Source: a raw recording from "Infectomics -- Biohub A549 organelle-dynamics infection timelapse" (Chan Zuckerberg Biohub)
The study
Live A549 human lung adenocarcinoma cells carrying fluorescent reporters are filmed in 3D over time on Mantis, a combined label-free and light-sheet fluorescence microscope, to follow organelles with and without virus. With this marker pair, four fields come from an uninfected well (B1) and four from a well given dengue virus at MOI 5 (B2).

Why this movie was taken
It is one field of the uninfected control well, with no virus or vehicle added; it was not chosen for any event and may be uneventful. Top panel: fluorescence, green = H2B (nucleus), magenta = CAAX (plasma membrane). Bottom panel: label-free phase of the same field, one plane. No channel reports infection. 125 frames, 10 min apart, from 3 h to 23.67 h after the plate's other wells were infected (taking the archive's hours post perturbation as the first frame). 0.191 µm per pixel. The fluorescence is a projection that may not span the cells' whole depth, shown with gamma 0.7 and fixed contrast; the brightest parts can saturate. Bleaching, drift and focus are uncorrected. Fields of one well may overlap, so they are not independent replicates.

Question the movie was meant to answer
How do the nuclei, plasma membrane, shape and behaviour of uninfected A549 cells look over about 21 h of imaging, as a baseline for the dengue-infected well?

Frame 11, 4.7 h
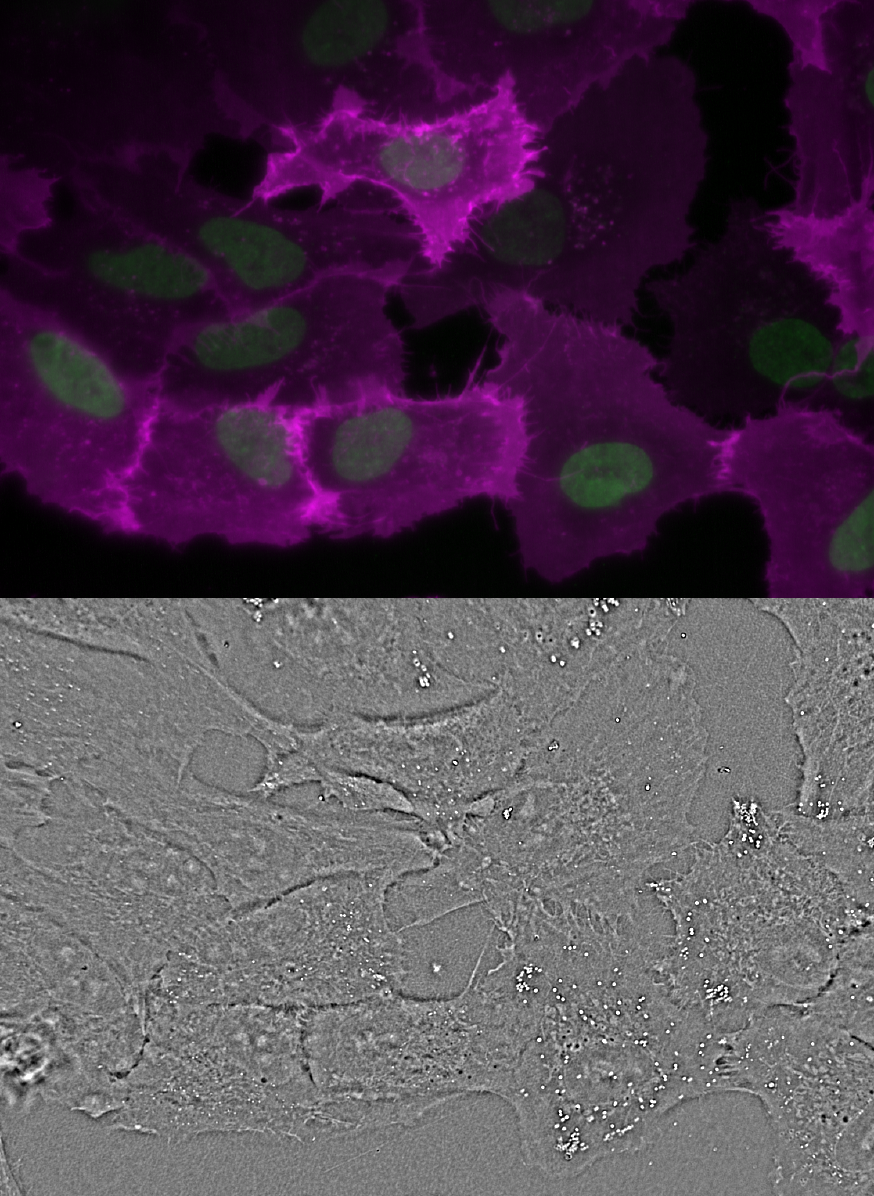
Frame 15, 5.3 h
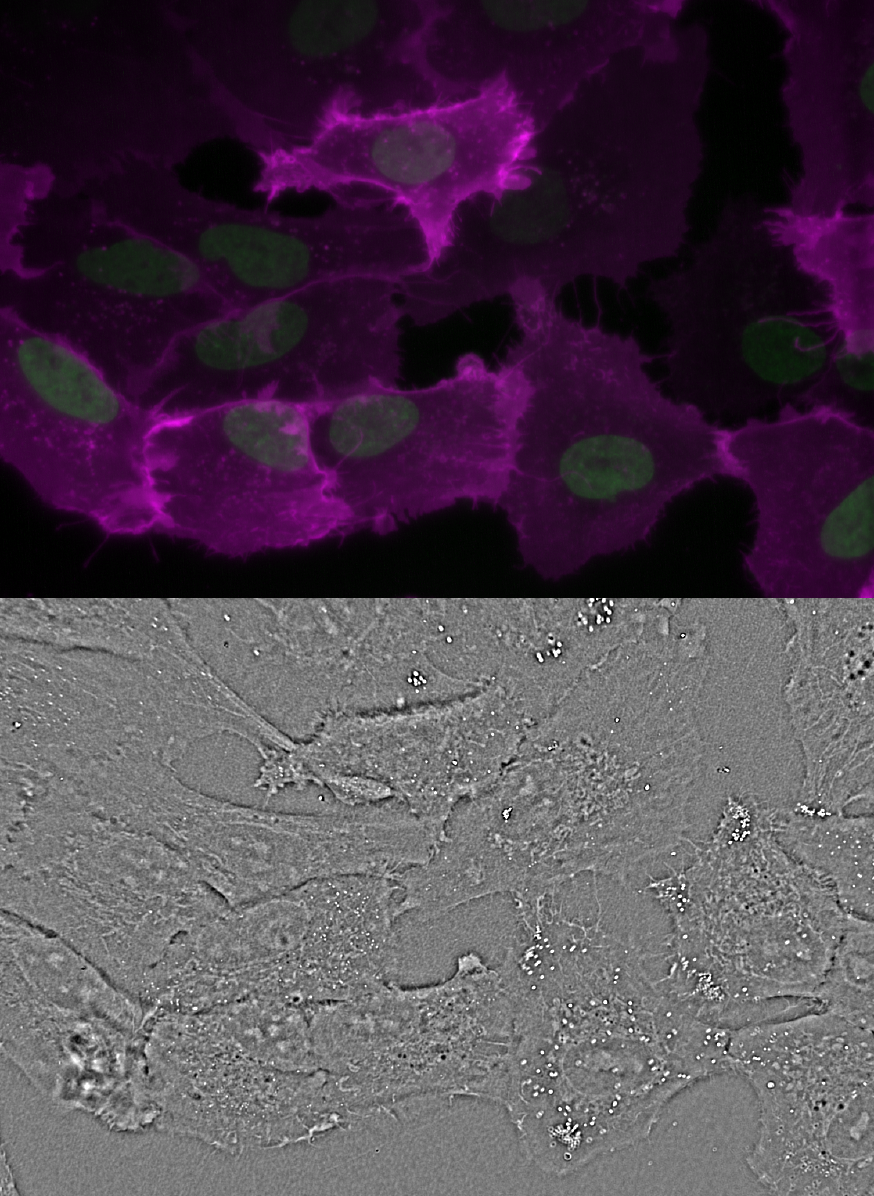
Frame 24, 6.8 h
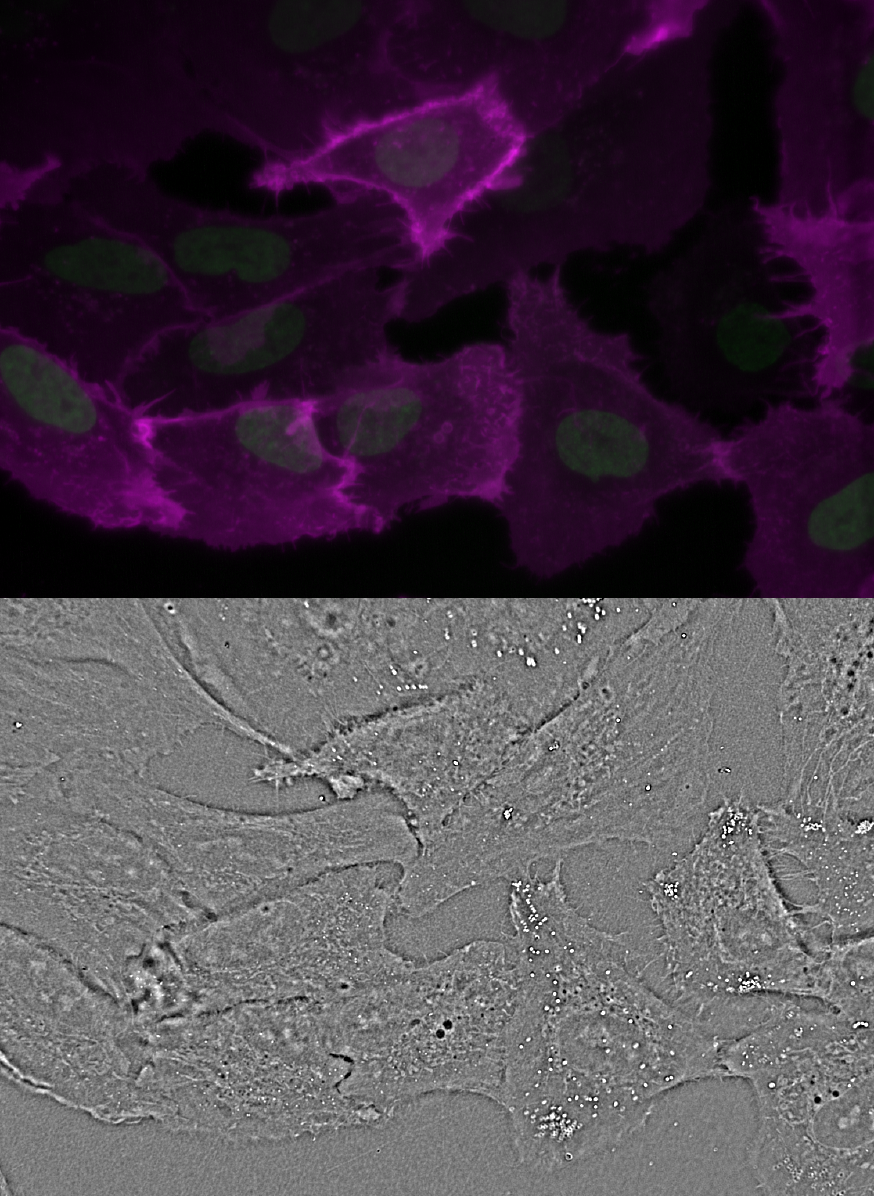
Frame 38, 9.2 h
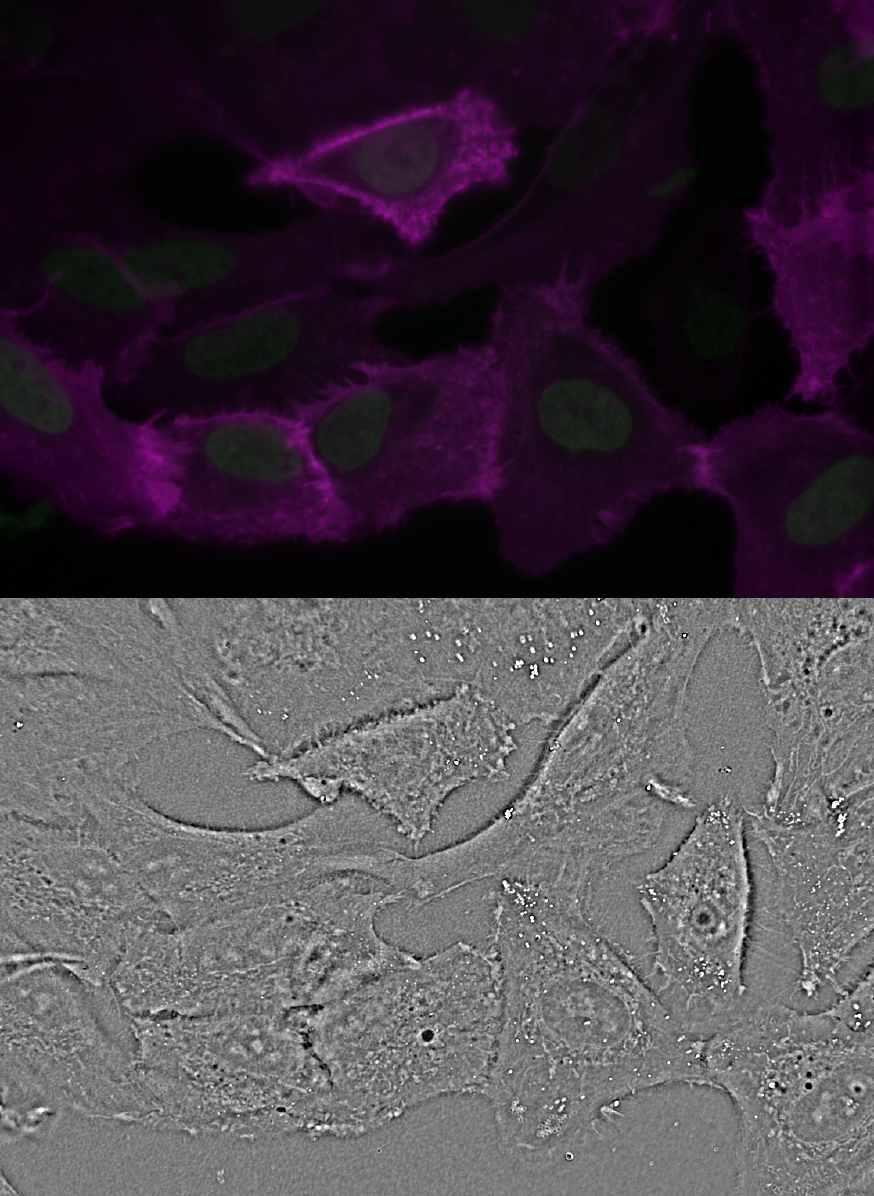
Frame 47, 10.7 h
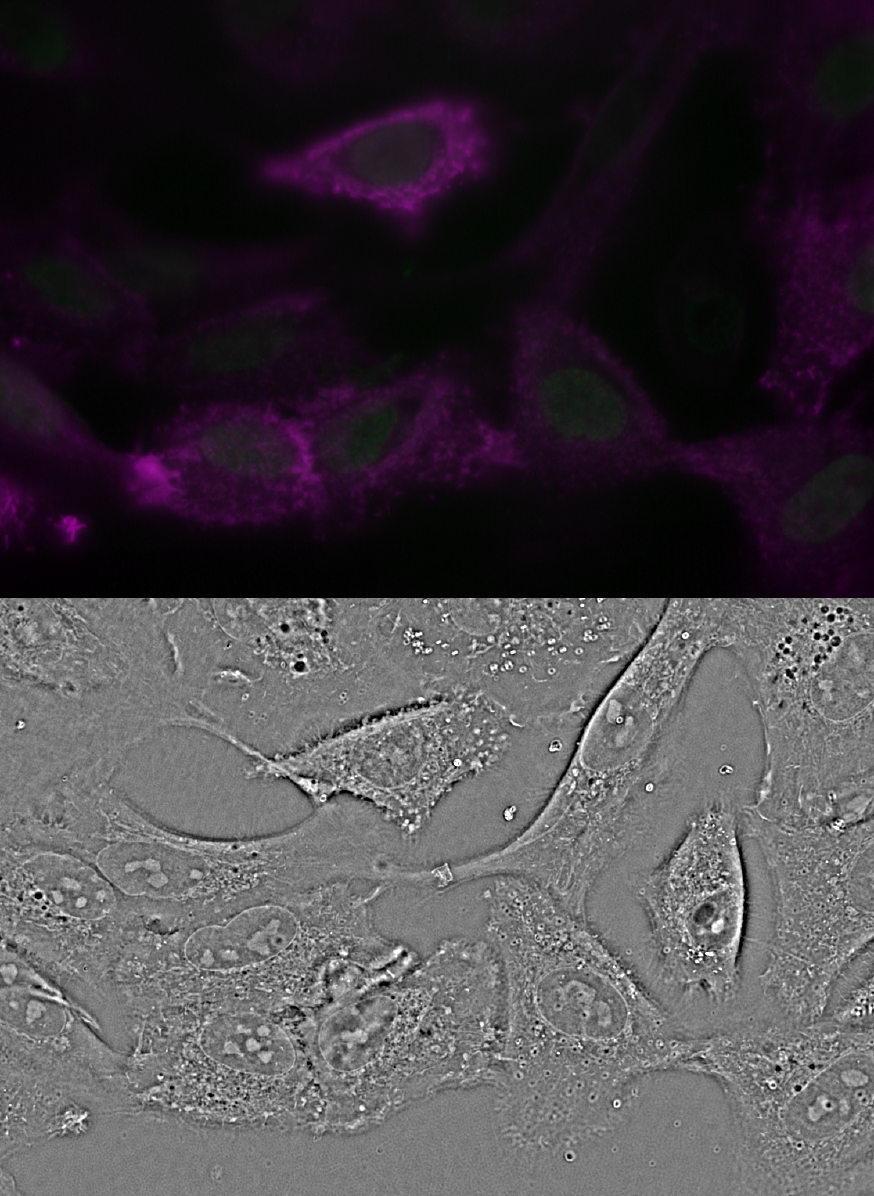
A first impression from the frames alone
A refractile clump is carried in one direction across several cells, then parks at their free tip. Phase shows an irregular, strongly refractile clump entering near the left end of the pair at about 4.7 h. It shifts steadily in the same direction until about 10 h, roughly 10 µm/h by rough contact-sheet estimate, while the nuclei beneath mostly hold position or move back and forth. It then slows over the right-hand half of the pair and by 18-20 h hangs off the tip beside the dying cell. The earlier notes do not explain it. Possible causes are dorsal membrane or actin flow carrying an attached corpse fragment, hand-over between neighbouring cells, a small cell crawling over the others, or passive sliding in medium. The persistent direction and long stall argue against free Brownian drift. Which cell surface carries it is inferred.

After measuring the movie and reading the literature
Debris slides over living cells, then stalls
In one uninfected culture field, one clump that looks like dead-cell debris moved about 45 µm across at least two lung cancer cells in 4 hours and then stalled; the clump seen at the end may be another piece, and what moved it was not tested.

Three needed tests could not be run: height in z (the stack is not in these files), a bead or free-particle control, and inhibition of cell contractility or actin. What carried the clump is therefore untested, and the claim is limited to one event in one field.

In this uninfected A549 field, phase shows an irregular refractile clump, roughly nucleus-sized, entering at the left edge at frame 10. Every-frame views follow it over the left cell, through the junction and onto the flat upper cell. The tracker gives 57.6 µm in 4.5 h for frames 11-38, with 96% of steps rightward. That includes a start cut by the field edge and a fading end; frames 11-35 give about 45 µm in 4 h, and 15-35 about 10.6 µm/h. Three nuclei shifted by no more than 3 µm net per axis, though one wandered about 5 µm. None of 12 tracks placed elsewhere matched. Two of three filter bands agree; the finest loses the blurred clump. The ride is real.

The link across frames 38-40 is weaker, as the clump fades and returns with a focus step. From frame 44 to 87 it jitters at the upper cell's right end at 2.2 µm/h net.

The ending is doubtful. The clump defocuses at frames 87-88 and disappears, and a larger mass comes into focus about 24 µm away, across the lower cell. By eye they overlap briefly, but the energy measurement does not prove it. I favour a second body or fragment (65%), not excluding one body that crossed out of focus.

What is it? No separate nucleus or CAAX outline follows it, and the late clump gives a weak green flake like other debris. The readings are mixed: green excess is absent in some late frames, and CAAX is higher inside at frame 70. Since the projection may miss the cell tops, dead-cell debris is an inference.

What moves it? The nearest paper I opened has beads carried toward the nucleus by actin flow, 13-16 times faster. This clump passed the upper cell's nucleus by about 16 µm, so that flow alone cannot explain the path. Movement by the surfaces it touches is my preferred account (55%); passive sliding (30%) is not excluded, since a lower-left clump also moved right on net.

It did not repeat in 2 other clumps here or in 5 other movies, which were sampled by eye only. The record does not mention it. It is a single case of a known kind, with small interest.

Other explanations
Passive sliding or slow medium drift of settled debris: about 30%. For: the lower-left clump also moved right on net. Against: the top clump did not, and the main clump later only jittered. Not excluded, as there is no free-particle control.
Small live cell crawling over the others: about 6%. Against: no separate H2B nucleus or CAAX outline; an unlabelled or out-of-projection cell remains possible.
Hand-over of a corpse by protrusions: about 6%. No wrapping seen, but the projection may miss the cell tops.
Several objects in frames 10-37: about 3%; the every-frame views are continuous.
Final position, as a separate question: a second body or detached fragment about 65%, one body crossing the lower cell out of focus about 35%. The overlap is visual only, and both the phase and the green signal have a gap near frames 86-90 that would fit one body passing out of the plane.

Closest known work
PMC5299216 (opened, passages), the nearest paper I opened: 1 µm poly-D-lysine beads on the Swiss 3T3 lamellipodium move toward the nucleus at 46.6 ± 23.3 nm/s, matching actin. Same: directed movement of a surface-bound object. Differs: a 1 µm bead at about 168 µm/h (13-16 times faster), within one cell and toward the nucleus; here a nucleus-sized clump crosses a cell boundary and passes a nucleus. Left as new: only that crossing and passing, in one event, mechanism untested.
PMC2518865 and PMC2777510 (abstracts only): directed or drifting virus movement on cell surfaces linked to retrograde actin flow. Same: cell-surface movement. Differs: single viruses.
PMC4514802 (abstract only): transformed epithelial cells crawl over a monolayer; bears on the crawling-cell rival. Differs: labelled live cells.
PMC13522565 (abstract only): epithelial cells engulf apoptotic cells in zebrafish; no engulfment is seen here.
Protrusion-driven dispersal of apoptotic targets over epithelium is remembered, not retrieved.

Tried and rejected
Stage drift: rejected in the sampled frames from 40; before that judged from nuclei only. Tracker artefact: 0 of 12 null tracks reproduced the motion, but the finest of 3 bands failed on the defocused clump. Focus step at 39-40: real, leaves a gap in identity. Could display processing make the ride? Phase is a single plane, so focus changes alter sharpness and can hide or reveal a clump, and can explain the apparent end; they do not readily make a continuous 10-37 track with nearly still nuclei. The fluorescence projection may miss the cell tops, so absence of H2B or CAAX is weak evidence. All 125 frames are kept at 10 min, with no averaging that I applied before tracking. Frame 89 of the tracker (461,990) was a jump onto granules and was not used. Common debris drift: not supported, not excluded.

